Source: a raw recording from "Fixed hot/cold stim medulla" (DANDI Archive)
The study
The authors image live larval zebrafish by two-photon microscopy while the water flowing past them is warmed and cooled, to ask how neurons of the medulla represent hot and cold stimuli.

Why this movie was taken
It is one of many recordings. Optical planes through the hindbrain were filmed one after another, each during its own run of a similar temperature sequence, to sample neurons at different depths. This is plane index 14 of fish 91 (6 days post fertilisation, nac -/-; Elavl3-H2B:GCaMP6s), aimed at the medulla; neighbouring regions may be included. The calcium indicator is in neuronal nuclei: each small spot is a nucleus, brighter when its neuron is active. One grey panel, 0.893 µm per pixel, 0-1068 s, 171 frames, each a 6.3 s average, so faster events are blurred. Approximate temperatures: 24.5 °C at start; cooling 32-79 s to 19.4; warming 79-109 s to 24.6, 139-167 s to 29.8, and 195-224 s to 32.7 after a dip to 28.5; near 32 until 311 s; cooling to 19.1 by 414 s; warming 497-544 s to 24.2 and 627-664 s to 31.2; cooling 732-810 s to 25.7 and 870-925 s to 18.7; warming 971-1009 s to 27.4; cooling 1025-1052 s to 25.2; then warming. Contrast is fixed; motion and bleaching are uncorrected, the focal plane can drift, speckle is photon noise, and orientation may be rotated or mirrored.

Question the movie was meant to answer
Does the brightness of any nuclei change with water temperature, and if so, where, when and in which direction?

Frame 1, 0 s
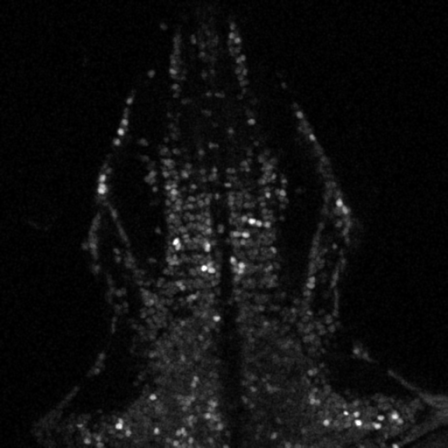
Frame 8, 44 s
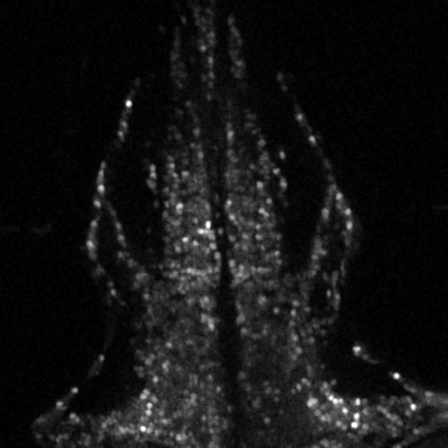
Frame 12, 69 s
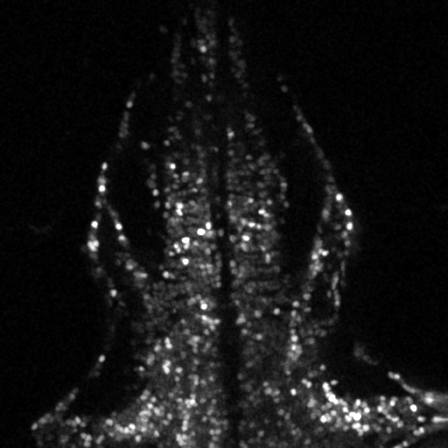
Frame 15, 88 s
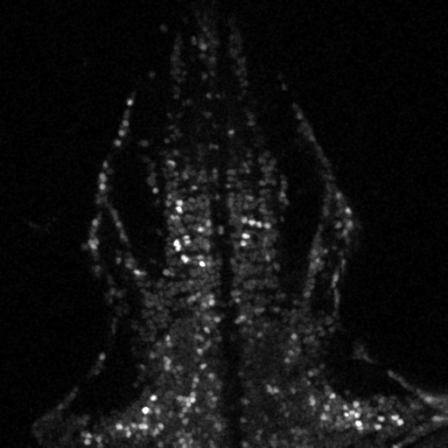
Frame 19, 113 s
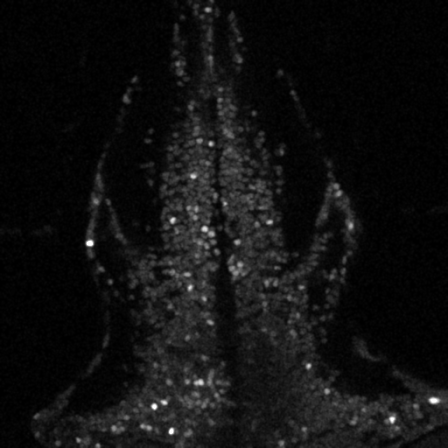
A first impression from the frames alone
Imaging depth seems to follow the direction of recent temperature change, not temperature itself, so it can mimic rate coding. Seen: three tissue states recur. During and just after cooling, the narrow end is sparse and the mid-hindbrain looks ladder-like (69-88, 364-446, 792-823, 911-942 s). During and after warming, packed nuclei fill it and the midline closes (113-251, 528-609, 666-697, 1005-1037 s). An intermediate state with beads along the midline returns during holds at quite different temperatures (25, 270-302, 477-484, 729, 854, 974-980, 1068 s). Near 24-26 °C all three states occur: 113-151 s (post-warming), 25 and 854 s (intermediate), 823 s (post-cooling). Even 32 °C and 19 °C holds both relax to the intermediate state. Inference: the plane responds to temperature change with a lag of tens of seconds and then recovers, the same shape as the proposed falling-temperature response. The notes link drift to temperature but not to this transient form. Uneven warming of chamber, gel and objective is likely; a change in the animal's tone or ventricle is possible.

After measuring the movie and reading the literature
Warming and cooling briefly shift the imaged depth
In this zebrafish recording the slice of brain in focus slid the same way in 5 of 5 coolings and the opposite way in 3 of 3 warmings from cold, then crept back. This can make neurons look tuned to temperature change, although many neurons really were brighter in the cold when depth was matched.

Limits first. The deciding tests (z-stack, dead fish or beads under the same flow) cannot be run here, and the direction rule fails in most warmings above 25 °C.

The shift is real in this movie. All 171 frames fall on one axis of anatomical similarity retraced again and again. It is nearly identical built from coarse shape, either half of the field, or quiet pixels only, so it is not activity in disguise. It moves as predicted in 5 of 5 coolings, 3 of 3 warmings from cold, and 1 of 4 warmings from 25 °C upward. Filtered temperature change predicts held-out depth with R2 0.89 against 0.44 for temperature; a time-reversed control reaches 0.77 in-sample against 0.92, so the form matters more than the number. Near 25 °C all three states occur, and holds at 32 and 18.5 °C relax to the middle one with constants near 29 and 47 s. The size, about one nucleus or more, is inferred from lateral decorrelation.

It does not generalise as stated. In three other planes of this fish, cooling fits in 12 of 13 ramps and warming from cold in 8 of 9, but warming from 24-25 °C upward in 0 of 11, as raw frames show. Two other fish fit in 19 of 20 ramps on an axis I could not verify as depth.

Can it mimic rate coding? In part. Of 552 fixed regions, 373 correlate with the change kernel. Depth predicts held-out signal at least as well as temperature in 154 of 250 cooling-like and 120 of 123 warming-like regions. But depth does not make the cold response: at matched depth 322 of 552 are over 1.5 times brighter during cooling than near 25 °C, and 7 dimmer (controls 54 and 123 brighter). Most of that persists in the cold hold (224 and 235 of 552), while active cooling adds little beyond controls. So after depth matching, cold level is better supported here than cooling rate, which favours the reader's caution.

Could processing create it? Averaging 6.3 s can blur motion but not create swings over tens of seconds; gamma 0.75 compresses brightness ratios; 0.05% of pixels saturate. The lack of motion correction leaves the motion visible. The reader's excerpted stills did not create it.

Explanation. Seen: stimulus-locked depth motion. Untested: its cause. An external thermal or flow disturbance is most likely (about 70%); the animal is not excluded.

Known? Event-locked axial motion causing false modulation is established in mice (PMC7318612). Only the thermal-flow case and its transient form remain new; the record does not describe them, and no paper on this dataset was found.

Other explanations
- Depth alone makes the cold response (about 5%). Against: at matched depth (69 and 911 s versus 804-823 s, frame correlation 0.82) 322 of 552 ROIs are over 1.5 times brighter and 7 are under 0.67; mean 35-40 versus 22-23. Repeat control 69 versus 911 s: 54 and 18. For: a second control at near-matched depth and temperature (25-31 versus 854-860 s) still gives 123 and 22, so slow change or bleaching adds part.
- The matched-depth response is cold level, not cooling rate. Largely supported: in the 18.5 °C hold (942-961 s) 224 of 552 are still over 1.5 times brighter than at 25 °C, and after the depth had relaxed (471-490 s) 235 are. Active cooling versus cold hold at matched depth adds only 94-118 up and 18-32 down, close to the controls; slow cooling at 26.6-27.5 °C gives 49 up and 11 down, depth only roughly matched. Slow nuclear GCaMP6s decay may carry part of the hold signal.
- Activity masquerades as depth (about 3% for this movie). Against: quiet-pixel, coarse-shape and half-field axes agree; anatomy changes visibly in Z1 and Z3. Not tested in the other two fish.
- Depth follows temperature level (under 5% here). R2 0.44 versus 0.89. In fish 62 level does nearly as well (0.82 versus 0.87).
- Elapsed time or one-way drift (under 2%). Against: states recur throughout.
- The animal's tone, ventricle or swelling (about 15-20%). Not excluded.
- Flow rate or line switching rather than heat (about 35%, inside the external cause). Fits the reversal above 25 °C and the start-of-run relaxation; not recorded.

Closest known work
- PMC7318612 (opened at passages), nearest: in mouse cortex, axial shifts of a few microns during running make boutons look modulated by behaviour; displacement is estimated against a reference stack and corrected. Same: event-locked z motion mimics tuning. Differs: mouse, synapses, locomotion, seconds. Left as new: only the thermal-flow case, with a transient form lasting tens of seconds and a sign that changes above 25 °C in sibling planes.
- PMC10310322 (opened at passages): larval zebrafish, H2B:GCaMP6s, heat, two-photon at 950 nm and 0.78 µm per pixel, planes 5 µm apart, CaImAn motion correction. Similar assay. Differs: laser heating, not flow; a search for drift, z-motion and focal-plane terms had no match.
- PMC12151342 (opened at passages): zebrafish temperature feedback and behaviour; the passages searched for drift, focus or axial motion showed none.
- PMC9518861 (abstract only): motion artefacts in two-channel neural imaging. Same general problem; no thermal stimulus in the abstract.

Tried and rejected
- Joint depth axis for Z14 with Z11: the two movies fell on separate axes. Post-warming Z14 frames approach post-cooling Z11 frames (best r 0.66; group means 0.35 versus 0.03-0.13 for other pairings), which supports the direction but not a scale.
- Depth in microns: plane step not in the record. The joint Z1-Z3 axis suggests ranges of 1.6 and 1.9 plane steps, approximate; at the 5 µm spacing of a similar study this would be 8-10 µm.
- A single linear change filter for Z11, Z3 and Z1: cross-validated R2 -0.08, -0.06 and -0.08, and no better than shifted data. Separate filters above and below 25 °C hold up only in Z11 (0.52), not Z3 (-0.13) or Z1 (0.10).
- A first fine-texture axis jumped between two blocks in fish 71, where vertical stripes are visible; replaced with coarser texture, still treated as weak.
- In-sample count of cooling-like ROIs explained by depth (159 of 250) replaced by the cross-validated one (154 of 250).
- Still frames for the deepest state: none available, so the deepest cooling frames cannot be matched to still ones.

